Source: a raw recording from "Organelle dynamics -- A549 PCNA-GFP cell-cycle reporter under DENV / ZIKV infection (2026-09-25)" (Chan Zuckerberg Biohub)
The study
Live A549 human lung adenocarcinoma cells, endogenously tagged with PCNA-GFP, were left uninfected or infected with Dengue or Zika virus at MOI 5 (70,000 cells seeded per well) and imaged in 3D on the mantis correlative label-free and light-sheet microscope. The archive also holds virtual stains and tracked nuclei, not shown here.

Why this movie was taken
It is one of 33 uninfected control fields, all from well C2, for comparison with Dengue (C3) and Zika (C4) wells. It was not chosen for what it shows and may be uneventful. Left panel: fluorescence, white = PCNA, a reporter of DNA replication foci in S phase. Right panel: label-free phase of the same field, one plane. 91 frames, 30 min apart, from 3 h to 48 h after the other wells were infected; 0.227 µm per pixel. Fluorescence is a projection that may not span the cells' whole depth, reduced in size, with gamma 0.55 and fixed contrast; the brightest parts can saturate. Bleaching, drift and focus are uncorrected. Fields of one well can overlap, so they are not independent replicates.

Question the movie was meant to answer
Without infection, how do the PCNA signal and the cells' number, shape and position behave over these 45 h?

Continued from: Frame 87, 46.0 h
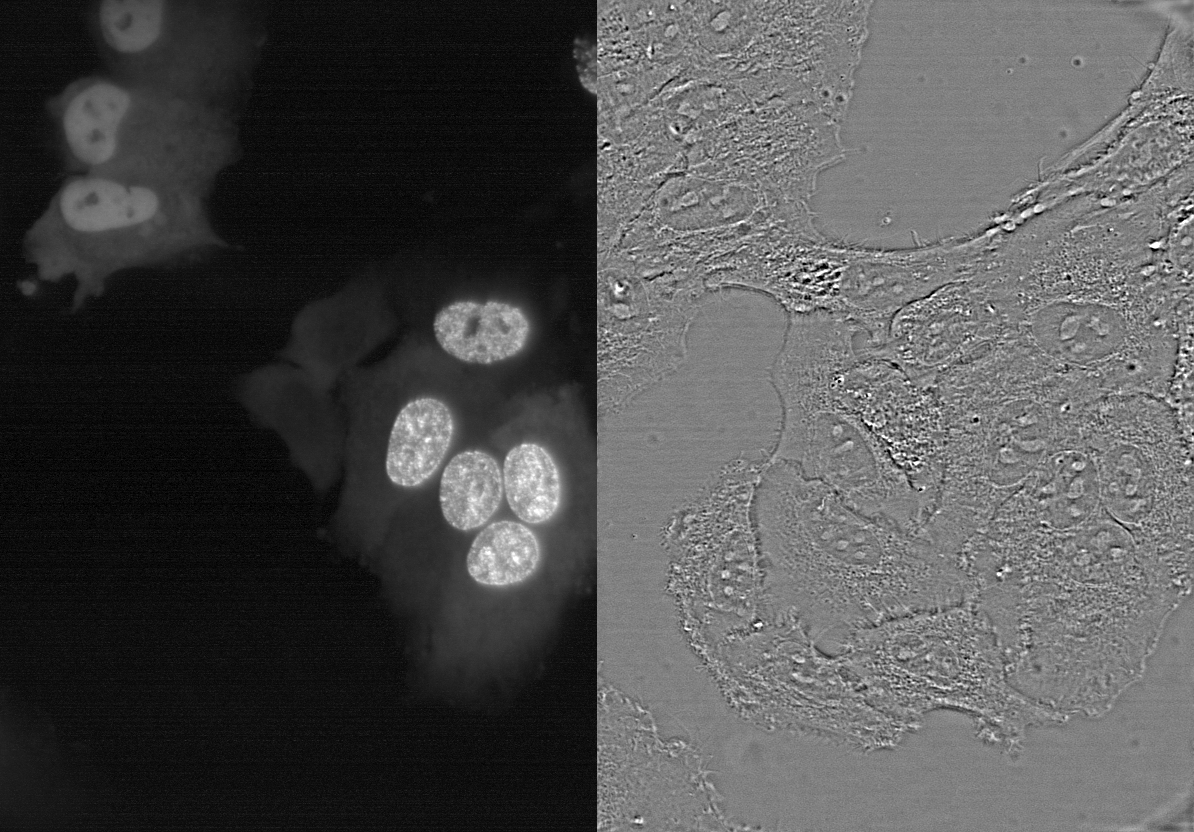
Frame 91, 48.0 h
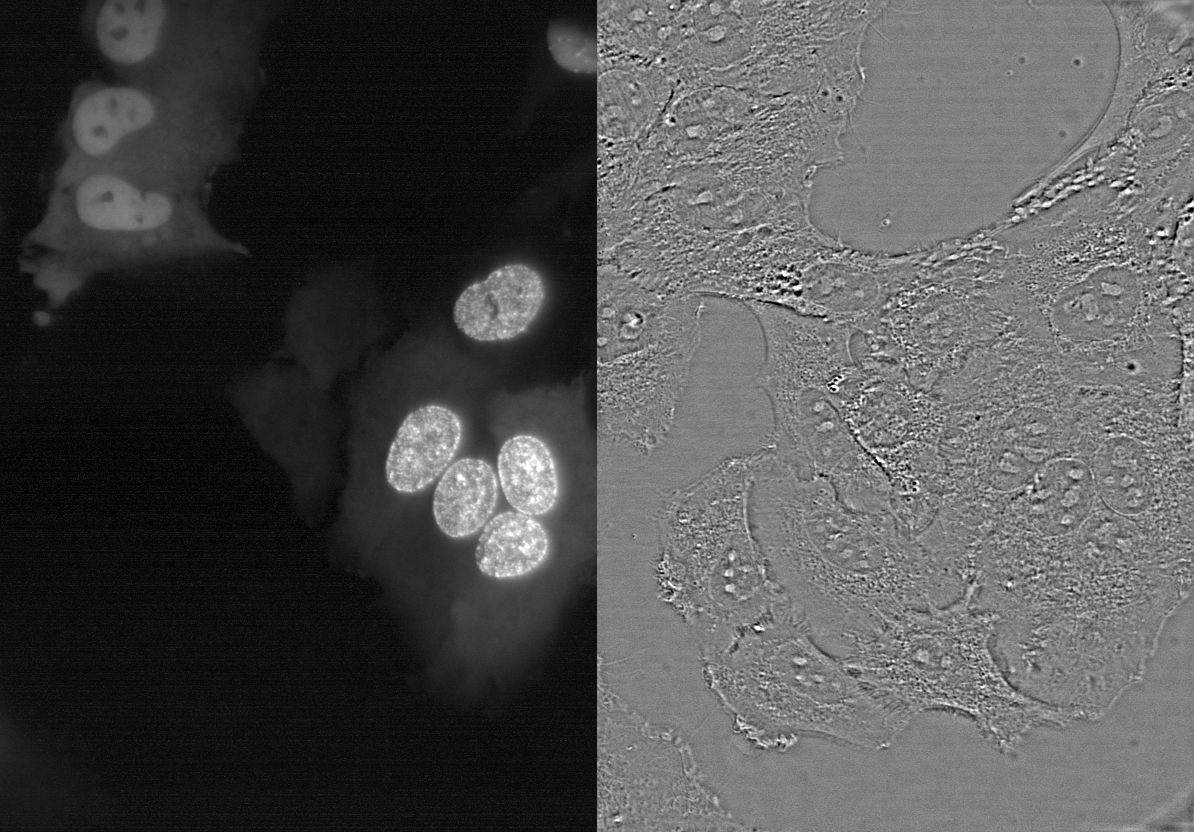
The upper sister born near 24.5 h, now at the field's right edge, finishes S phase. Part of its nucleus has stayed in view throughout; its PCNA sits in coarse, late-S-like foci through 47.5 h and is nearly smooth by 48.0 h, so most clamps have been unloaded within about 30 min, as in earlier cells here. Its S phase lasted about 15 h.

The four granddaughters are still replicating, 10 to 12.5 h after entry, with foci along the nuclear rim and throughout the interior. The lowest nucleus's largest clusters give way to smaller, more numerous ones, so the coarsening I noted at 46.0 h had not yet committed it to late S; mid S fits better. The cell that entered by 41.0 h keeps dense, fine foci as its nucleus rotates.

The delayed-G2 cell's daughters remain smooth 20 h after birth, one still with its two probable micronuclei: a prolonged G1 or quiescence, unresolved when the movie ends. Nearby PCNA-poor cells spread into the gap between islands, narrowing it.

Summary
Uninfected A549 cells run the replication and division cycle asynchronously, and PCNA reports the steps. It is smooth in G1, gathers into foci as clamps load in S, becomes smooth again in G2, and spreads through the rounded cell at mitosis. The lower central cell divides at about 8.0 to 8.5 h. Its daughters enter S by 16.0 and 18.0 h and divide by 30.5 and 31.5 h, completing cycles of 22 to 23 h. All four granddaughters enter S between about 35.5 and 38 h and are still replicating at 48.0 h. S phases bounded at both ends last about 10.5 to 16 h, G2 about 1.5 to 7 h, and completed G1 about 4 to 16 h, so G1 and G2 vary most proportionally. Upper-left daughters born near 28 h never form foci. PCNA-poor cells also divide repeatedly, with daughters seen at 18.5, 20.5, 31.5 and 41.5 h and after a rounding at 40.5 h. Cells contract onto retraction fibres for mitosis, bleb, respread and migrate, and the separate islands become linked by about 36 h.

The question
The movie answers this partly. PCNA cycles between smooth and focal states without synchrony (3.0, 18.5, 27.0 and 33.0 h) and remains bright in replicating nuclei at 48.0 h. Clearly tagged nuclei in view rise from four to about nine through division, although migration across the field edge also changes the count. PCNA-poor cells increase too, but their indistinct borders prevent an exact total. Rounding is brief, with respreading usually under way within an hour or two, and the cell-free area falls from roughly 58 to 25% of the field as the islands expand and join. I saw no clear death. S phase is longer here than the 7.2 h measured in HeLa cells [PMC3447815]; whether that is typical of this line or a cost of tagging or imaging is unknown. One field with few lineages cannot give population rates, and protein amount cannot be read reliably from uncorrected, partly saturated intensity.

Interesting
1. The upper-left cell with the longest G2 kept a handful of tiny PCNA foci from 20.5 to 27.0 h, one of its daughters carries two small PCNA-positive bodies that look like micronuclei, and both daughters stay smooth for 20 h. Unfinished replication or damage passed to the daughters would link these, as p21 does in other cells [PMC5364389]. But the uppermost cell's daughter, tracked beside them, also stays smooth for 23 h after a G2 of only about 2 h, while her probable sister forms foci by 35.0 h, so local crowding or chance is an alternative. The prolonged smooth state is certain, the micronuclei are likely, the cause is not known. A live CDK2 sensor with DNA, p21 and 53BP1 staining, across densities, would help.

2. G1 shortens from roughly 7 to 10 h in the first sisters to 4 to 7.5 h in their daughters. Inherited CDK activity or growth signalling could explain it. The shift is likely in this lineage but may be chance. Many tracked lineages with CDK2 and ERK reporters would test it.

3. PCNA-poor cells divide, clearly at 18.0 to 18.5 h and 41.0 to 41.5 h, so nuclear tracking by fluorescence alone could miss a cycling subpopulation. I am confident they divide, but mosaic tagging is only probable. Total PCNA staining, EdU labelling and genotyping of sorted cells would test it.

